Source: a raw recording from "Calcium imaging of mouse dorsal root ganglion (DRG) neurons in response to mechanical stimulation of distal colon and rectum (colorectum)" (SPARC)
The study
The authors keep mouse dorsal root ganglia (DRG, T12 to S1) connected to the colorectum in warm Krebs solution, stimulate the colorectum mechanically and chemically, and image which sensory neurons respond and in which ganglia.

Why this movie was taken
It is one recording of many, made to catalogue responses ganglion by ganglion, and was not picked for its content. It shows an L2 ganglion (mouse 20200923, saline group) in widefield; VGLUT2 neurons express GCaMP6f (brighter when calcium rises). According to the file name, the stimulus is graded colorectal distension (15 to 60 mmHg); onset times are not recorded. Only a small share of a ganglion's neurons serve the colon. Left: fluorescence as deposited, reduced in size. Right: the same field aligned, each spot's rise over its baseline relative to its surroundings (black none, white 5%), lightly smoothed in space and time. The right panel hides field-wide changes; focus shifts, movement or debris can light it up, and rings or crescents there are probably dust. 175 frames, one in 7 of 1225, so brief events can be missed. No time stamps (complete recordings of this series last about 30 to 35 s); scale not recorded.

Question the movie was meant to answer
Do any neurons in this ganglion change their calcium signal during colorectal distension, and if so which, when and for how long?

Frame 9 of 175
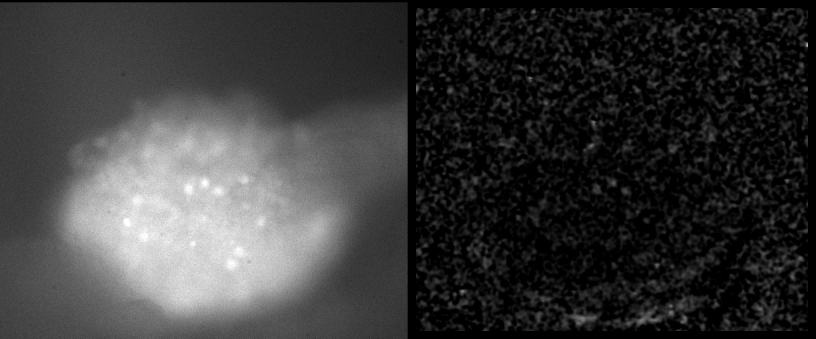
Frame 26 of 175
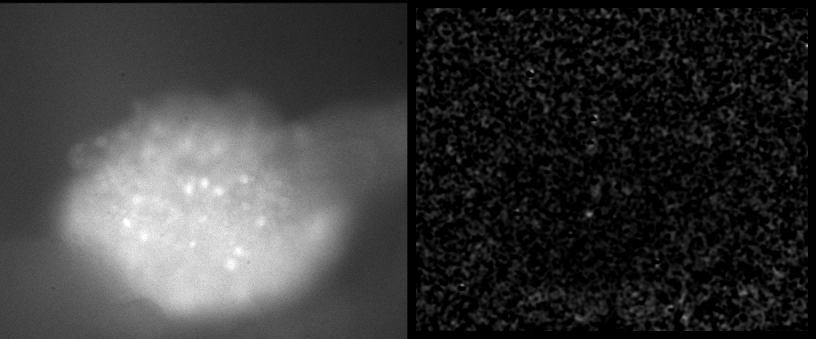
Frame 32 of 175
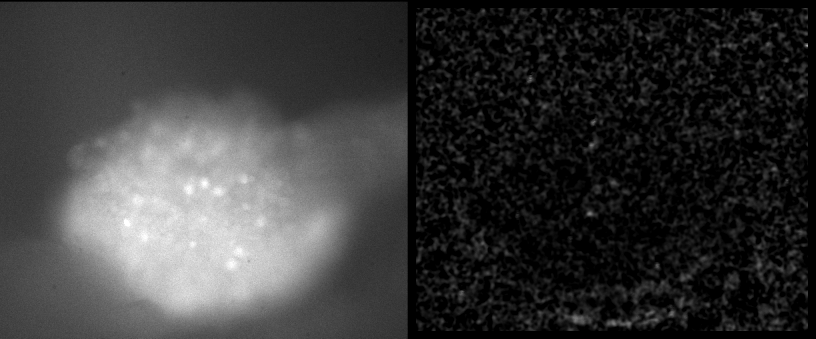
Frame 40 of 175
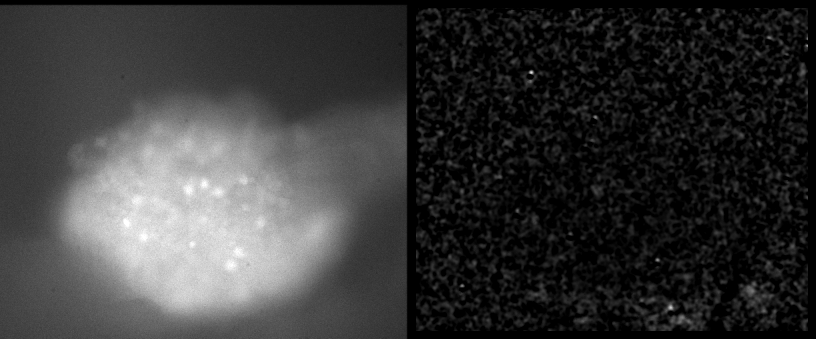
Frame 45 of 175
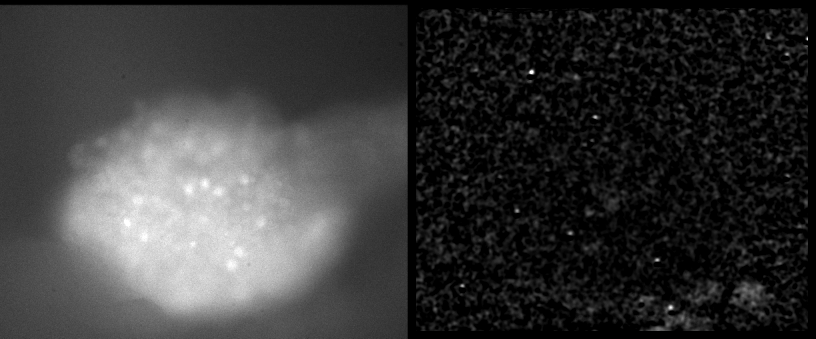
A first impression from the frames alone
Ganglion is displaced in four equal-length, growing steps, probably reporting gut stretch mechanically. The frames show four abrupt shifts, each held about 4.4 to 4.6 s and spaced about 6 s apart (assuming the usual recording length). Each carries the tissue farther than the last, and no fifth shift follows. Graded distension steps held for a few seconds are known from a related preparation, as cited in the notes. That distension drives the shifts is inference, because no pressure was logged. If correct, the movement supplies the missing stimulus times, and any calcium analysis that ignores it risks false graded responses.

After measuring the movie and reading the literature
Gut inflation probably tugs the ganglion in steps
In this movie a mouse nerve ganglion is shifted four times, a little farther each time, most likely because inflating the attached gut pulls on it, a movement the dataset's authors already reported and corrected for.

What cannot be tested comes first: there is no pressure log, no unaligned frames and no recording with the nerve slackened, so the cause of the movement is inferred.

When the colon is inflated, the ganglion wired to it is probably tugged. In this file the tissue is nearly still, because the depositors appear to have aligned it; the image frame and the dust on the optics move instead. The black strip along the top edge therefore records how far each frame had to be shifted.

That strip steps to 3.6, 5.8, 7.8 and 12.0 reduced pixels and falls back to 0.7 to 2.7 after each step. Each step lasts 24.3 to 25.2 sampled frames, with onsets 32 to 33 frames apart. Eight of 12 speck candidates follow it. The observation is confirmed, with the correction that the ganglion returns most of the way between steps. Taking one frame in seven cannot create steps this long, though it blurs their onsets.

The protocol applied 15, 30, 45 and 60 mmHg in 5-second steps. If each step is 5 seconds, the file lasts about 35 seconds, as expected. Four growing steps that rise and return appear in 4 of 4 distension movies and in 0 of 2 shear movies. The count is softer than it looks: two of the four are the same ganglion (r = 0.994 at a one-frame lag), two are only 'probably' distension by file name, and the T13 steps are below half a pixel. Clear evidence comes from three recordings of two mice. In the other mice, specks did not confirm the shift (0 of 14 in L1). One shear movie also moves, with vibration and a single plateau, so movement alone is not a sign of distension. Traction through the nerve cannot be separated from other mechanical coupling.

The bright patch on the ganglion's lower right edge grows with the steps (r = 0.976); an opposite value in a check came from my misplaced region. Movement or imperfect alignment at an edge could produce it, so it should not be read as graded neural activity without further tests. I did not test individual neurons.

None of this is new biology. The nearest paper I opened, PMC7991386, says that distension or shearing usually moves the ganglion more than 30 micrometres, describes the alignment that removes it, and captions a figure as the translational shifts of all frames in a typical distension protocol. It reports up to 50 micrometres at 60 mmHg and warns that the motion confounds signal extraction. I could not view the figure. What is left is practical: the shift kept in the deposited files could supply missing stimulus times.

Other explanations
Other mechanical coupling (valve kick, bath level or chamber pressure rather than nerve traction): same timing; for, shear also moves ganglia; against, held plateaus that grow with step number. Not separable without slackening the nerve. About 4%.
Manual stage movement or refocusing: would move the whole field; against, equal durations, return after each step, and the same cadence in a second run and another mouse. About 1%.
Registration artefact without real motion: for, residual jumps of about 1 px; against, camera-fixed specks move up to about 11.5 px with the border while the tissue stays aligned, so tissue and camera must have moved relative to each other in the L2 recordings. For L1 and T13 this check failed or could not be made. About 1%.
Spontaneous gut contraction: against, regular graded cadence in 4 of 4 distension movies. About 2%.

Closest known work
Nearest: PMC7991386 (opened). Same preparation, stimulus, motion and correction, and by its caption it plots frame shifts for a distension protocol. What differs: the passages read give the shift only as maxima or at 60 mmHg, not at each pressure.
PMC6513768 (opened, passages only): earlier preparation with the same 5-s pressure steps; says translation must stay within a few microns for optical recording; no displacement trace in the passages read.
PMC9518861 (not opened, search result): general correction of motion-induced fluorescence artefacts in two-channel neural imaging.
Left as new: only using the residual shift to recover missing stimulus times.

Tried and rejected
My first region for the bright patch at lower right in the change panel was misplaced and gave r = -0.79. Placed correctly, the patch follows the staircase: r = 0.976, with levels 32, 82, 130, 193 in the steps and 1 to 4 between them. It lies on the ganglion's edge, where movement, tilt or imperfect alignment could produce it; a calcium change there was not excluded.
Tissue registration alone does not show the staircase. Border darkness in shear movie 20200515 is not motion: all four borders change together. Template correlation alone was dropped as a test, since a rising trend gives r = 0.68 in a shear movie; the rise-and-return test replaced it. Speck tracking in the other mice found no usable camera-fixed specks. Lyr1 is not a duplicate: image detail correlates 0.56 between the movies against 0.89 and 0.91 within each, and the gaps differ. Shared speck positions suggest the same camera.
Sampling one frame in 7 and smoothing cannot create steps of about 25 frames, but it blurs onsets to about one sampled frame and may hide brief overshoots. The border is in the left panel, which is not smoothed or aligned by the movie's preparers. There is no projection. Individual neurons were not tested.

